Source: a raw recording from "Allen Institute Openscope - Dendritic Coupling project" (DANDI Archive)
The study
Awake head-fixed mice, free to run on a wheel, watch Gabor-patch sequences and natural movies; after habituation, later sessions violate the patterns. A dual-beam two-photon mesoscope images two depths of visual cortex at once, to ask whether coupling between apical dendrites and somata depends on how well input matches predictions.

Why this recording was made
It is one of many collected across mice, areas and sessions, and was not chosen for what it shows. Female mouse 698808, 92 days old (Rbp4-Cre;Camk2a-tTA;Ai93), area AM; GCaMP6f in layer 5 pyramidal neurons, brighter when calcium rises with activity. Left: nominal depth 19 µm, aimed at apical dendrites. Right: 349 µm, aimed at cell bodies. A bright cell can ghost at the same spot in the other panel. Blank screen 0 to 9.8 s; then regular Gabor sequences without violations to 50.1 s (four 0.3 s images, then 0.3 s blank, every 1.5 s). Mean running speed is 0 cm/s except 1, 3 and -1 in successive 2.5 s bins from 20 to 27.5 s. The 160 frames each average three raw frames (9.5 Hz; about 0.3 s per frame), blurring fast events. Motion-corrected and denoised by the authors; fixed contrast set separately per panel, gamma 0.7. Scale not recorded; orientation may be rotated or mirrored.

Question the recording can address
Does fluorescence change in either plane, where and when, and does any change relate to the stimulus, to running, or to signal in the other plane?

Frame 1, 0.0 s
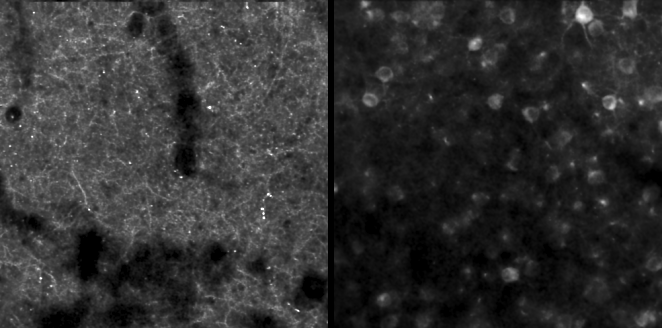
Layer 5 pyramidal neurons span the cortex. Their somata integrate input and fire at depth, while their apical dendrites climb to layer 1 and branch into a tuft that, from other work, receives much of the feedback from higher areas. Spikes can back-propagate up the trunk, and tuft calcium spikes can drive bursts below, so tuft and soma may act together or apart. This recording watches both compartments while a resting mouse goes from a blank screen to a predictable Gabor sequence, giving a baseline for how they respond when nothing violates the pattern.

In the shallow plane GCaMP6f fills a dense mesh of fine processes, probably mostly tuft branches, interrupted by dark blood vessels that exclude the indicator. In the deep plane scattered somata appear as rings because GCaMP6f stays largely out of the nucleus. Small bright spots between them are probably dendrites cut across as they ascend, and one bright cell near the edge shows several thin processes.

The screen is blank and the mouse is still, so this is unstimulated cortex at rest. A few somata outshine their neighbours, but one frame cannot separate raised calcium from stronger expression or better focus, and tufts cannot be matched to somata by eye.

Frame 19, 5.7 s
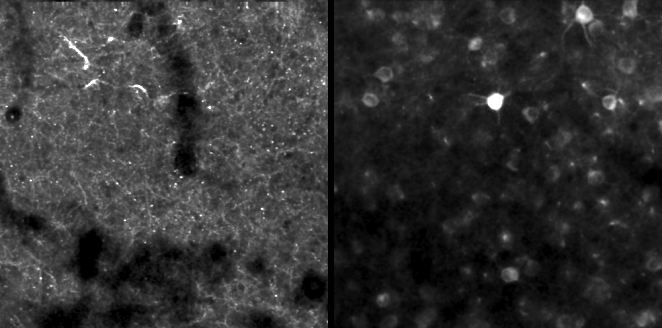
Spontaneous activity is appearing in individual neurons while the mouse sits still before a blank screen. One deep soma brightens modestly by 3.8 to 4.7 s, then by 5.7 s saturates across its whole body, with several proximal dendrites now visible. Most of its neighbours barely change, so this is most likely a burst of spikes in one cell, with calcium entering through voltage-gated channels.

In the shallow plane, single short segments flare at 1.3 to 1.6 s, as a soma at the field's edge brightens, and at 2.5 to 2.8 s. At 3.8 s a much broader event lights many branches on both sides of the large vessel. It is fading by 4.1 s, when further segments light beyond the vessel, and dim by 4.7 s. A faint, out-of-focus patch in the deep plane brightens with it, perhaps a soma above or below focus. A different set lights at 5.7 s. Several segments flaring together could belong to one tuft crossing the plane repeatedly, driven by back-propagating spikes or local dendritic spikes. The later set coincides with the bright soma, but its elongated branches lie away from that soma's position, so they are not simply its ghost. Whether they belong to it is unproven.

The bright cell near the edge stays steady, favouring high baseline fluorescence over a transient.

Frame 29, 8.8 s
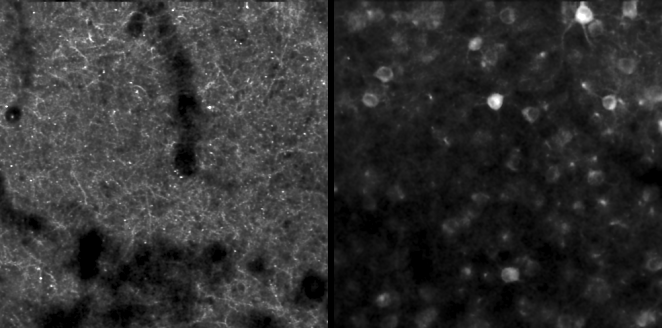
The same tuft fires twice while the screen stays blank and the mouse sits still. Its branch segments fade from 5.7 s to near baseline at 7.2 s, relight together at 7.9 s, and are dim again by 8.8 s. At 8.2 s a further branch, meeting the first at a fork, flares with a side twig. This repeated co-activation supports a single tree, with the second event invading more of it, perhaps through a regenerative dendritic calcium spike, although back-propagating bursts could also do this.

The bright soma stays saturated until 8.2 s and softens by 8.8 s. The round patch at its position in the shallow plane, probably its ghost, is strongest around 6.3 to 6.6 s, weakens at 7.2 s and recovers by 7.9 s, suggesting that the soma also fired again beneath saturation. Two events in step make this soma a stronger candidate partner for the tuft, but another upper soma and a lower one also brighten around 7.9 s, so the link is unproven.

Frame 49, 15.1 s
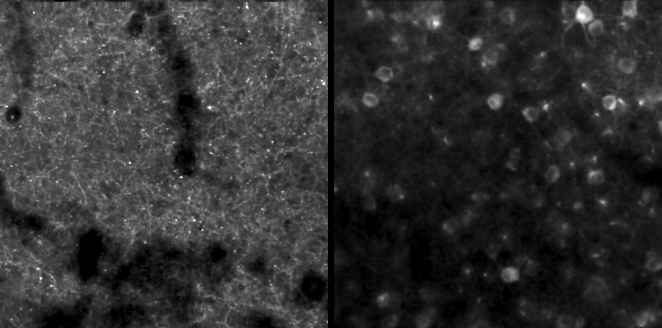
The Gabor sequence begins at 9.8 s, but layer 5 does not respond as a population; activity still moves from one cell to another. The soma that had saturated falls to a dim ring by 9.8 s, consistent with calcium being cleared after its burst. Another, previously faint soma is bright at 11.0 s and peaks at 11.3 s, then fades over several seconds. Its neighbour brightens modestly at 14.2 s, and by 15.1 s another soma near the edge and a small probable dendrite beside a mid-field soma flare.

The tuft plane is equally sparse. A group of fine, beaded segments lights at 10.7 to 11.0 s, dims by 11.3 s and relights at 12.3 s. It lies near the earlier tuft but occupies different segments, so it says little about that tuft's partner, the now dim soma. No soma below follows both rises. Beading and thinness leave open that these are layer 5 axons rather than tuft. A separate row of puncta brightens from about 9.8 s, peaks at 10.7 s and fades by 13.6 s. A thin straight process flares at 10.1 to 10.4 s and again at 13.6 s. Onset responses in a few processes are possible, but similar spontaneous events preceded the stimulus, and later cycles do not repeat them in step.

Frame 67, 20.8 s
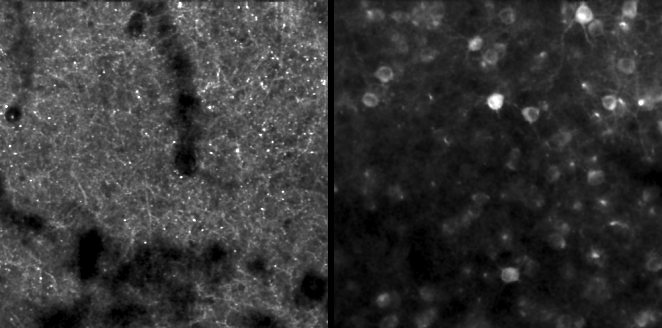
Layer 5 moves from sparse, scattered activity to a wider event in both planes. The edge soma that flared at 15.1 s is dim by 16.1 s, when another soma brightens briefly. From 17.0 to 19.9 s the somata stay nearly unchanged, yet in the tuft plane the row of puncta seen earlier lights again by 18.0 s, peaks near 18.9 s and fades. With no matching change at that position below, this is not a ghost, and its repeated firing suggests one process whose parent lies outside the view. The fine beaded segments that lit at 10.7 and 12.3 s flare again at 20.2 to 20.5 s, still without a partner below.

By 20.8 s diffuse fluorescence has risen across nearly the whole of both planes, and many tuft puncta and several elongated segments light together, especially on one side of the large vessel. Below, the soma that burst at 5.7 s saturates again and several probable dendrites brighten, while most somata change little. The branches that accompanied its first burst stay dark, which weakens that pairing unless a weaker burst failed to reach them.

Running first registers in the bin beginning at 20 s, so arousal or movement-related input could be recruiting the neuropil. Earlier Gabor cycles evoked nothing comparable, which argues against a simple visual response. The planes do not shift sideways, but a slight change of focus or blood volume could add to the diffuse rise.

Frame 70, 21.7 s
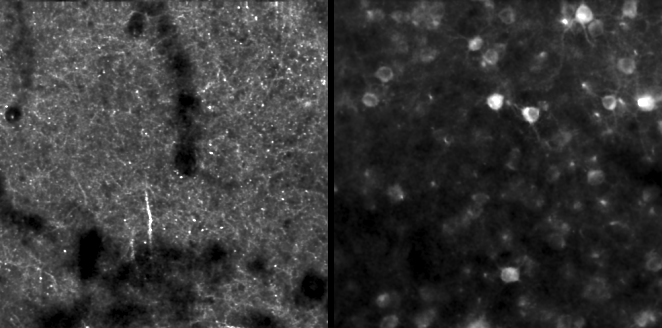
The wider event breaks up into a rapid sequence of single-cell activations over a raised background. The soma that fired at 20.8 s stays saturated through 21.4 s. At 21.1 s a soma at the edge of the field saturates and its dendrites stand out, while several tuft segments beside the large vessel flare and largely fade by 21.4 s. At 21.7 s a different tuft branch, a long one past the vessel's end, lights along its length just as another soma and its proximal dendrites brighten. A small probable dendrite beside the steadily bright cell also flares.

The newly firing somata brighten close in time to tuft flares, as expected if bursts invade the tuft or dendritic spikes drive bursts, but these coincidences do not prove that they belong to the same cells. The long branch lies far from that soma's position, so it is not its ghost.

Most somata stay unchanged and these flares are staggered, so a focal shift cannot explain them. Diffuse fluorescence meanwhile stays raised in both planes, probably summed weak activity in many out-of-focus dendrites and axons. Slight running may be raising excitability broadly, while strong bursts remain confined to a few cells.

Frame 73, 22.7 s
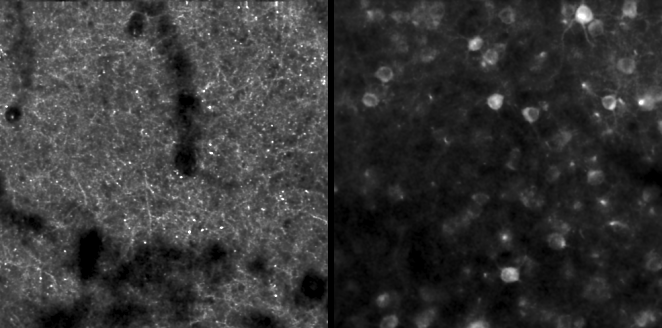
The recruited cells are now clearing calcium, and activity passes to a new one. The long tuft branch has already dimmed by 22.1 s and is close to its surroundings by 22.4 s. Over the same period the neighbouring pair of deep somata return towards rings and their proximal dendrites fade. The edge soma falls to a haze, leaving a compact bright spot beside it, probably a dendrite seen in cross-section. With no sign of re-firing, these look like single brief bursts followed by calcium extrusion. Two somata fade alongside the branch, so timing alone cannot assign its parent.

At 22.7 s a previously faint lower soma brightens, strongest on one side, together with a curved process and a spot that had begun rising at 22.4 s. They could be separate cells firing together. Tuft puncta in the lower half of the shallow plane also look slightly brighter, but no large branch lights. Running rises to about 3 cm/s in the bin from 22.5 s, yet most somata stay unchanged, so any drive from movement remains selective.

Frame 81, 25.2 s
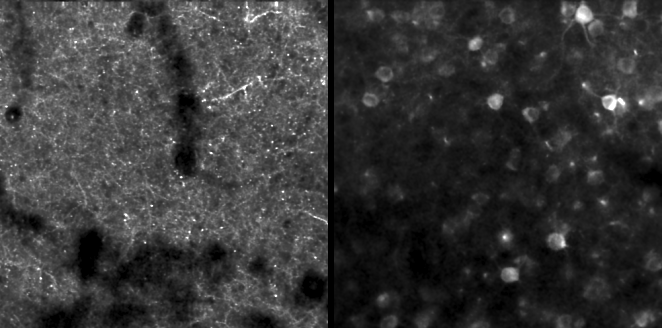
Tuft and somatic activity coincide, separate, then coincide again. At 23.0 s a group of tuft segments in the lower half of the shallow plane flares together, fading by 23.6 s. The lower soma and the compact spot, both already rising at 22.7 s, peak in the same 23.0 s frame and then fall. The three therefore share a time course, as expected of a tuft, trunk and soma or of separate cells driven together.

The triangular cell then fires strongly: its soma and proximal dendrites brighten at 24.0 s, saturate at 24.3 s, and are clearing calcium by 24.9 s. No large tuft branch lights during that burst, so either its back-propagating spikes failed to raise visible calcium in the tuft or its tuft is out of view.

At 25.2 s a long branch beside the vessel and others farther away light together. The lower soma fires again and the small probable dendrite beside the triangular cell flares. The lower soma's two events accompany different tuft branches, weakening any fixed pairing. Running stays slight, and most somata still do not join in, although diffuse fluorescence remains raised in both planes.

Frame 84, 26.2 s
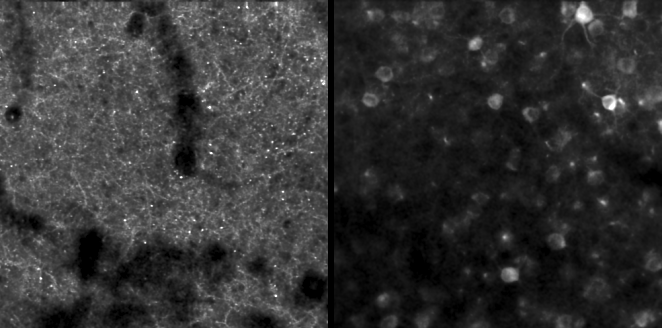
The cells recruited at 25.2 s are ending their burst, and the thin tuft branches lose their signal before the somata do. The branch beside the vessel and those farther away stay lit together at 25.5 s, then fall almost to their surroundings by 25.8 s. Their similar time course fits one tuft or tufts driven together. Fine branches have a high surface-to-volume ratio, so extrusion probably empties them quickly, while the lower soma fades more gradually towards a dim ring by 26.2 s. In V1, too, layer 5 somatic transients decay more slowly than dendritic ones [PMC6974354].

The triangular cell brightens again at 25.5 s, with the small dendrite beside it, and both then decline, suggesting renewed spiking before its earlier calcium had cleared. This time the tuft branches are lit too, so the triangular cell rivals the lower soma as a possible partner. The branches, lower soma and small dendrite were already bright at 25.2 s, before the triangular cell's main rise, but slow indicator kinetics prevent a firm order. Most other somata stay unchanged and nothing follows the Gabor cycle, although diffuse fluorescence stays above its level before the slight running.

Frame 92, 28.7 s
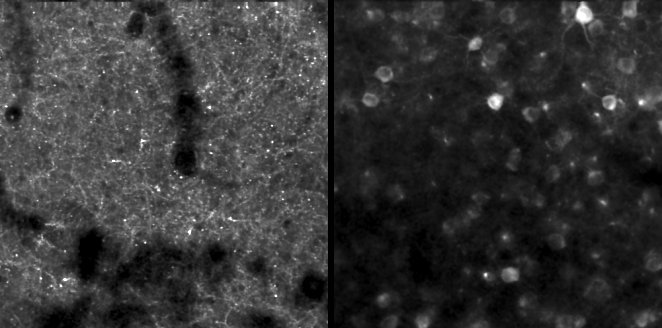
Somatic bursts occur here without an obvious tuft event, and then a tuft flares as running has ended. The persistently bright upper cell begins to brighten by 27.1 s, saturates at 27.4 s and is declining by 28.7 s, so it does fire on top of its high baseline. The soma that burst at 5.7 and 20.8 s saturates again at 28.4 s and has already started to dim by 28.7 s. No large branch lights with either saturation, and the branches that accompanied its first burst again stay dark. That either weakens the pairing or means a weaker burst did not reach the tuft; in V1, about 40% of layer 5 somatic events fade before the distal tuft [PMC6974354].

At 28.7 s, many short segments across the lower half of the shallow plane light together. A compact spot beside a steadily filled soma brightens sharply, and another soma brightens modestly. Nothing matches the spot's position above, so it is not a ghost; it may be an ascending trunk carrying calcium between tuft and soma. Recorded running is zero from 27.5 s, so movement is not needed for such events. Diffuse fluorescence stays raised in both planes, so whatever state lifted it outlasts the movement.

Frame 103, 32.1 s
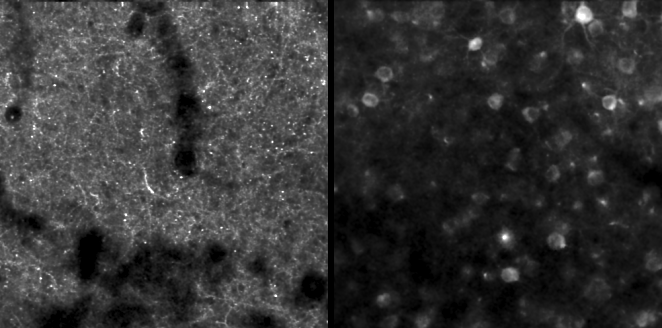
Activity keeps passing between cells with the mouse still, and one tuft branch now rises twice in step with a probable dendrite below. The soma that had fired at 28.4 s clears to a ring while an upper soma brightens sharply at 29.3 s, saturates by 29.6 s, stays bright through 30.3 s and then slowly declines. A thick forked branch near the edge of the shallow plane is already lit at 29.0 s, before that soma rises, peaks at 29.3 s and has largely dimmed by 29.9 s. Its lead and distance make that soma a weak partner. The compact spot that flared at 28.7 s and a soma at the field's edge are bright over the same seconds and are alternatives.

Near the end of the large vessel, a branch that had flared weakly at 23.0 s brightens modestly at 30.9 s, dims by 31.5 s and relights strongly at 32.1 s with other segments. The compact spot in the deep plane that peaked at 23.0 s follows the same sequence. It lies away from the branch, arguing against a ghost and making it a candidate ascending trunk. The lower soma joins at 23.0 and 32.1 s but not at 30.9 s, so it may be the parent failing to fire visibly once, or simply co-active. Most somata remain unchanged across these Gabor cycles.

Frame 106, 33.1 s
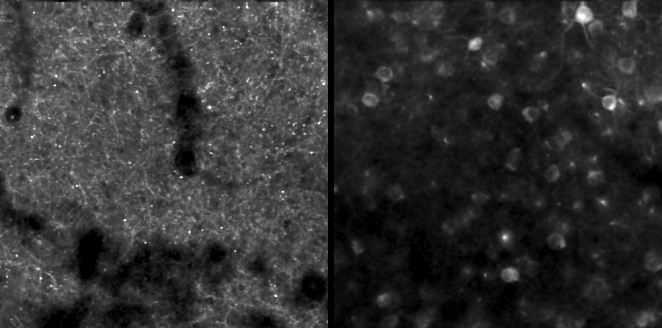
The tuft event at 32.1 s ends as a single brief transient, with no re-firing over the next second. The long branch near the end of the large vessel loses most of its signal by 32.5 s and is only a faint line by 32.8 s. The curled segment above it, a beaded row farther up and short segments towards the edge fade over the same frames. This shared decay fits one tuft crossing the plane repeatedly, or several tufts driven together.

Below, the nearby soma that joined at 32.1 s is slightly brighter at 32.5 s and then declines to a dim ring by 33.1 s, consistent with slower clearance from a larger volume. The most prominent compact spot holds nearly steady to 32.8 s and has lost about a third of its rise by 33.1 s. If it is the ascending trunk, its thicker calibre or continued activity could explain the lag; the branch and spot have risen together repeatedly, so the slower decay alone does not break their link.

A faint lower soma near the edge appears from 32.8 s, and the triangular cell and its proximal dendrites brighten modestly by 33.1 s, without a large tuft flare. Most somata remain unchanged, and the diffuse fluorescence that has been raised since 20.8 s starts to fall in both planes.

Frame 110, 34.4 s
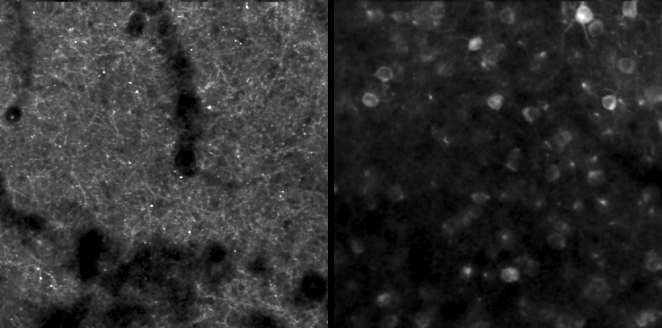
Layer 5 is returning to a quieter state. The diffuse fluorescence that had stayed raised in both planes since 20.8 s falls back to its earlier level by about 34 s, nearly seven seconds after recorded running ended, so it may follow a slowly fading arousal state rather than movement itself.

The prominent compact spot dims smoothly from 33.1 s to a weak glow by 34.4 s, without re-brightening. That favours slow clearance over continued activity, as expected of a thick trunk, although its round halo could also mean the top of a soma lying just out of focus. Its slower decay than the tuft branch therefore does not rule out a shared cell.

A second spot, on the other side of the one that flared at 28.7 s, rises at 33.7 s, peaks at 34.0 s and is falling by 34.4 s. A small lens-shaped soma brightens and dims over the same frames, so the two may share a cell or input, but nothing visibly connects them. The tuft plane shows no large branch event, so these transients stayed local or belong to tufts outside the view. The mouse is still and most somata are unchanged, with no population response to the Gabors.

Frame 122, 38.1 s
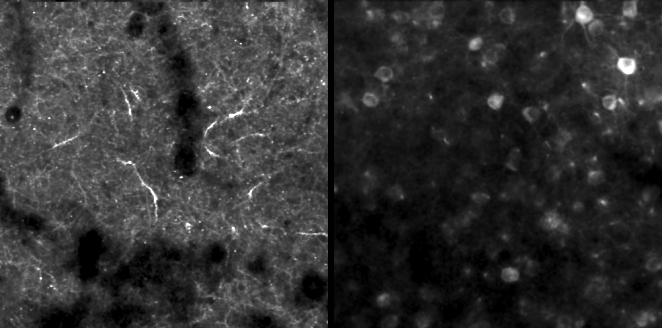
Layer 5 goes from near quiet to one of the strongest tuft events of the recording while the mouse sits still. From 34.4 to 36.9 s neither plane shows a clear transient: the spot that fired at 34.0 s finishes clearing and the somata keep their baseline rings. An upper soma then brightens briefly at 37.2 s, and a small process below the triangular cell flares at 37.5 s.

By 38.1 s long, thick branches light together on both sides of the large vessel. Below, a dim ring near the edge saturates, a mottled patch appears lower down and another soma brightens modestly. The branches lie away from the saturated soma's position, so they are not its ghost.

Such elongated, near-synchronous signals suggest calcium invading much of a tuft, by a dendritic spike or a back-propagated burst. One wide tree or several could be involved. The saturated soma and the mottled patch, perhaps a soma out of focus, rise in the same frame, so either could be the parent. Many preceding Gabor cycles evoked nothing similar, so a simple stimulus response is unlikely.

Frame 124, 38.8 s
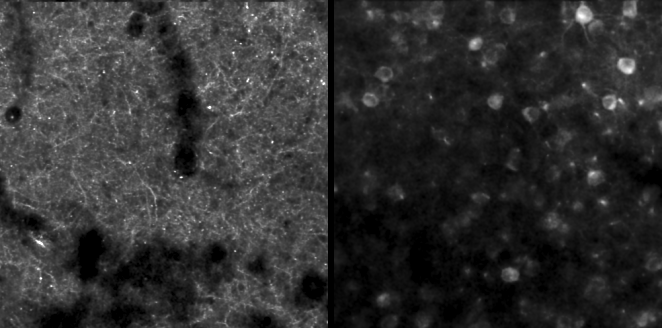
The large tuft event ends without re-firing, and its branches lose calcium together. Long segments on both sides of the large vessel are already weaker at 38.4 s and only faint lines by 38.8 s, the thickest keeping slightly more signal. This parallel decay fits one broad calcium event, such as a dendritic spike or back-propagated burst, but several tufts driven together would fade the same way.

The candidate parent soma stays saturated at 38.4 s and is dimmer, though still filled, at 38.8 s. Such a lag is expected if a larger volume clears more slowly, though saturation could hide further spiking. The mottled patch also lingers at 38.4 s before softening, so it remains a rival.

At 38.8 s activity moves on: a short, thick dendritic segment flares beside a vessel near the opposite edge of the tuft plane, as another soma brightens below. Their positions do not match, which rules out ghosting but leaves their pairing unproven. The mouse is still, and most somata do not join.

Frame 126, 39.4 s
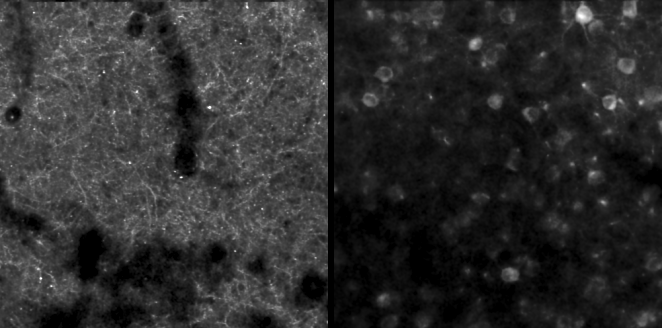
The recent bursts are ending, and layer 5 drops back towards its sparse baseline with no clear new activation in either plane. The candidate parent of the broad tuft event declines smoothly from a filled soma at 38.8 s to a dim ring by 39.4 s, with no second rise. Renewed strong firing is therefore unlikely, and its lag behind the tuft branches fits slower clearance from a large soma. The mottled patch fades over the same frames, so decay alone does not separate the two rivals.

The short dendritic segment beside the vessel weakens at 39.1 s and is almost lost by 39.4 s. That makes it a brief, local calcium rise, perhaps a dendritic spike or one stretch of a tuft lying in the plane. The soma that brightened with it dims more slowly, so a pairing remains possible but unproven. The mouse is still, and the continuing Gabors recruit no visible population response.

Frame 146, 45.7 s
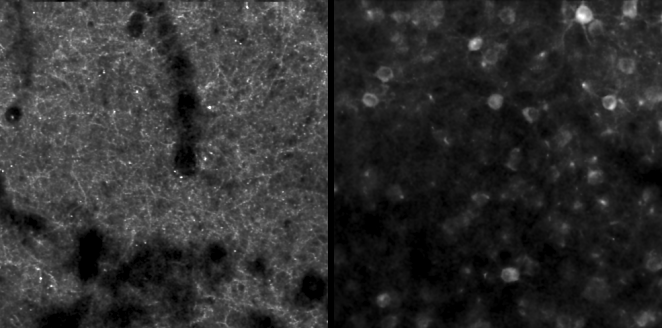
The tuft that fired broadly at 38.1 s fires again at 39.7 to 40.0 s, more weakly, before layer 5 settles into sparse activity. The same long branches on both sides of the large vessel relight and are dim again by 40.3 s, so these segments act as a unit, as one tree would. Below, the mottled patch rises and falls with them, while the soma that saturated at 38.1 s stays at its resting ring. Repeated pairing makes the patch the stronger candidate parent, although a weak event could leave the other soma's calcium unchanged and two co-active tufts remain possible.

The lens-shaped soma brightens at 40.3 s, 41.6 s and most strongly at 43.2 s, then is dim by 44.1 s. At 44.1 s the soma that first burst at 5.7 s brightens clearly for about half a second. Its earlier candidate branches again stay dark. It does not saturate this time, so few spikes may have been involved.

In the tuft plane, a small group of puncta near the edge lights at 43.5 s and a short row at 44.4 to 44.8 s, each brief. Nothing comparable brightens at those positions below, so they are not ghosts; they are probably local dendritic signals, axons or fragments of tufts mostly out of view. The mouse is still, and about four predictable Gabor cycles pass without recruiting the population.

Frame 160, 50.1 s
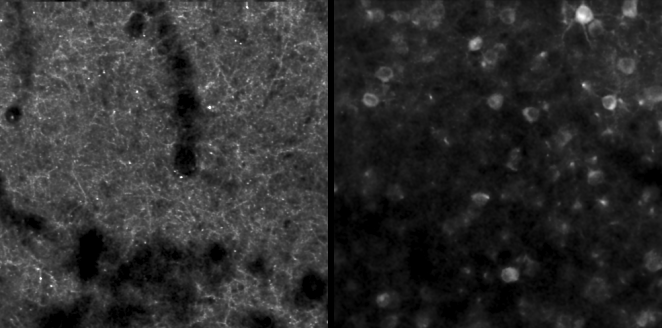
A strong tuft event interrupts sparse activity, with the mouse still and the Gabors predictable. At 46.3 to 46.7 s the short, thick segment that flared at 38.8 s lights again, and the soma that brightened with it then rises slightly. The repeat strengthens that pairing a little, without proving it. At 47.9 to 48.2 s a long branch beside the large vessel lights along its length, with scattered puncta and a thin process beyond the vessel's end. All are near baseline by 48.5 s, consistent with a dendritic spike or back-propagated burst reaching parts of one tuft, or several tufts together.

Below, a soma near the edge brightens at 47.9 s and is dimmer by 48.5 s, making it the closest match in time, though its position differs and its parentage is unproven. The lens-shaped soma flares only by 48.5 s, after the branch has gone dark, then clears slowly through 50.1 s; this makes it a poor candidate parent.

Sparse activity in both compartments thus continues to the end, sometimes coinciding, without visible recruitment of the population by each Gabor cycle.

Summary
Layer 5 pyramidal neurons integrate input at the soma and in an apical tuft near the surface. Back-propagating spikes or local dendritic spikes can raise calcium in the tuft, which GCaMP6f reports. Here both compartments were sparsely active throughout. Before a blank screen, many branches flared at 3.8 s, then one soma saturated at 5.7 s as another branch group flared at 5.7 and 7.9 s. After the Gabors began at 9.8 s, activity still passed from cell to cell. At about 20.5 s, as slight running began, diffuse fluorescence rose across nearly all of both planes and stayed up until about 33 s, well after running ended. Many puncta and staggered bursts rode on it, and branches flared at 25.2 and 32.1 s. Layer 5 then quietened until long branches on both sides of the large vessel lit at 38.1 s and, more weakly, at 40.0 s. Another branch fired at 47.9 s. By 50.1 s the tufts were near baseline.

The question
Partly. Fluorescence clearly changes in both planes: tuft branches at 3.8, 5.7, 25.2, 32.1, 38.1, 40.0 and 47.9 s, and individual somata at 5.7, 20.8, 21.1, 24.3, 28.4, 38.1 and 44.1 s. Neither plane's overall signal follows the 1.5 s Gabor cycle, where a 2% modulation would have shown, and similar events preceded the Gabors; single-cell tuning cannot be excluded. The diffuse rise coincides with the only running, exceeds the wandering in two recordings of this mouse sitting still, and resembles a running mouse whose diffuse signal fell during pauses. One bout cannot prove the link, and focus or blood volume may add to it. Strong events at 28.7 and 38.1 s occurred without running. Tuft and somatic signals sometimes coincide (23.0, 25.2, 38.1 s) and sometimes do not (18.9, 24.3 s). Without traced trunks, the movie cannot show that they belong to the same cells.

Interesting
1. Repeats help to judge partners. The branches of 38.1 s refired at 40.0 s with the mottled patch but not with the soma that had saturated. The soma of 5.7 s burst again at 20.8, 28.4 and 44.1 s without the branches that first accompanied it. In V1, almost all layer 5 tuft events appear in the soma, while about 40% of somatic events fade before the distal tuft [PMC6974354], so a dark tuft does not exclude a pairing. I am confident of the repeats, not the anatomy. Volumetric trunk tracing and longer recordings would test it.

2. Some shallow signals recur with no partner below: a row of puncta at 9.8 to 13 and 18.9 s, and fine beaded segments at 10.7, 12.3 and 20.2 s. They could be layer 5 axons, or tufts whose somata are out of view. A structural or axonal marker would separate these; blocking dendritic calcium channels or NMDA receptors would test for local dendritic spikes.

3. Tuft branches dimmed before somata after 25.2, 32.1 and 38.1 s. Slower somatic kinetics are known in V1 [PMC6974354], and thin processes probably clear calcium faster. I am moderately sure of the lag, though display saturation and continued firing could exaggerate it. Fitting unsaturated decays in traced cells, with faster imaging, would test this.

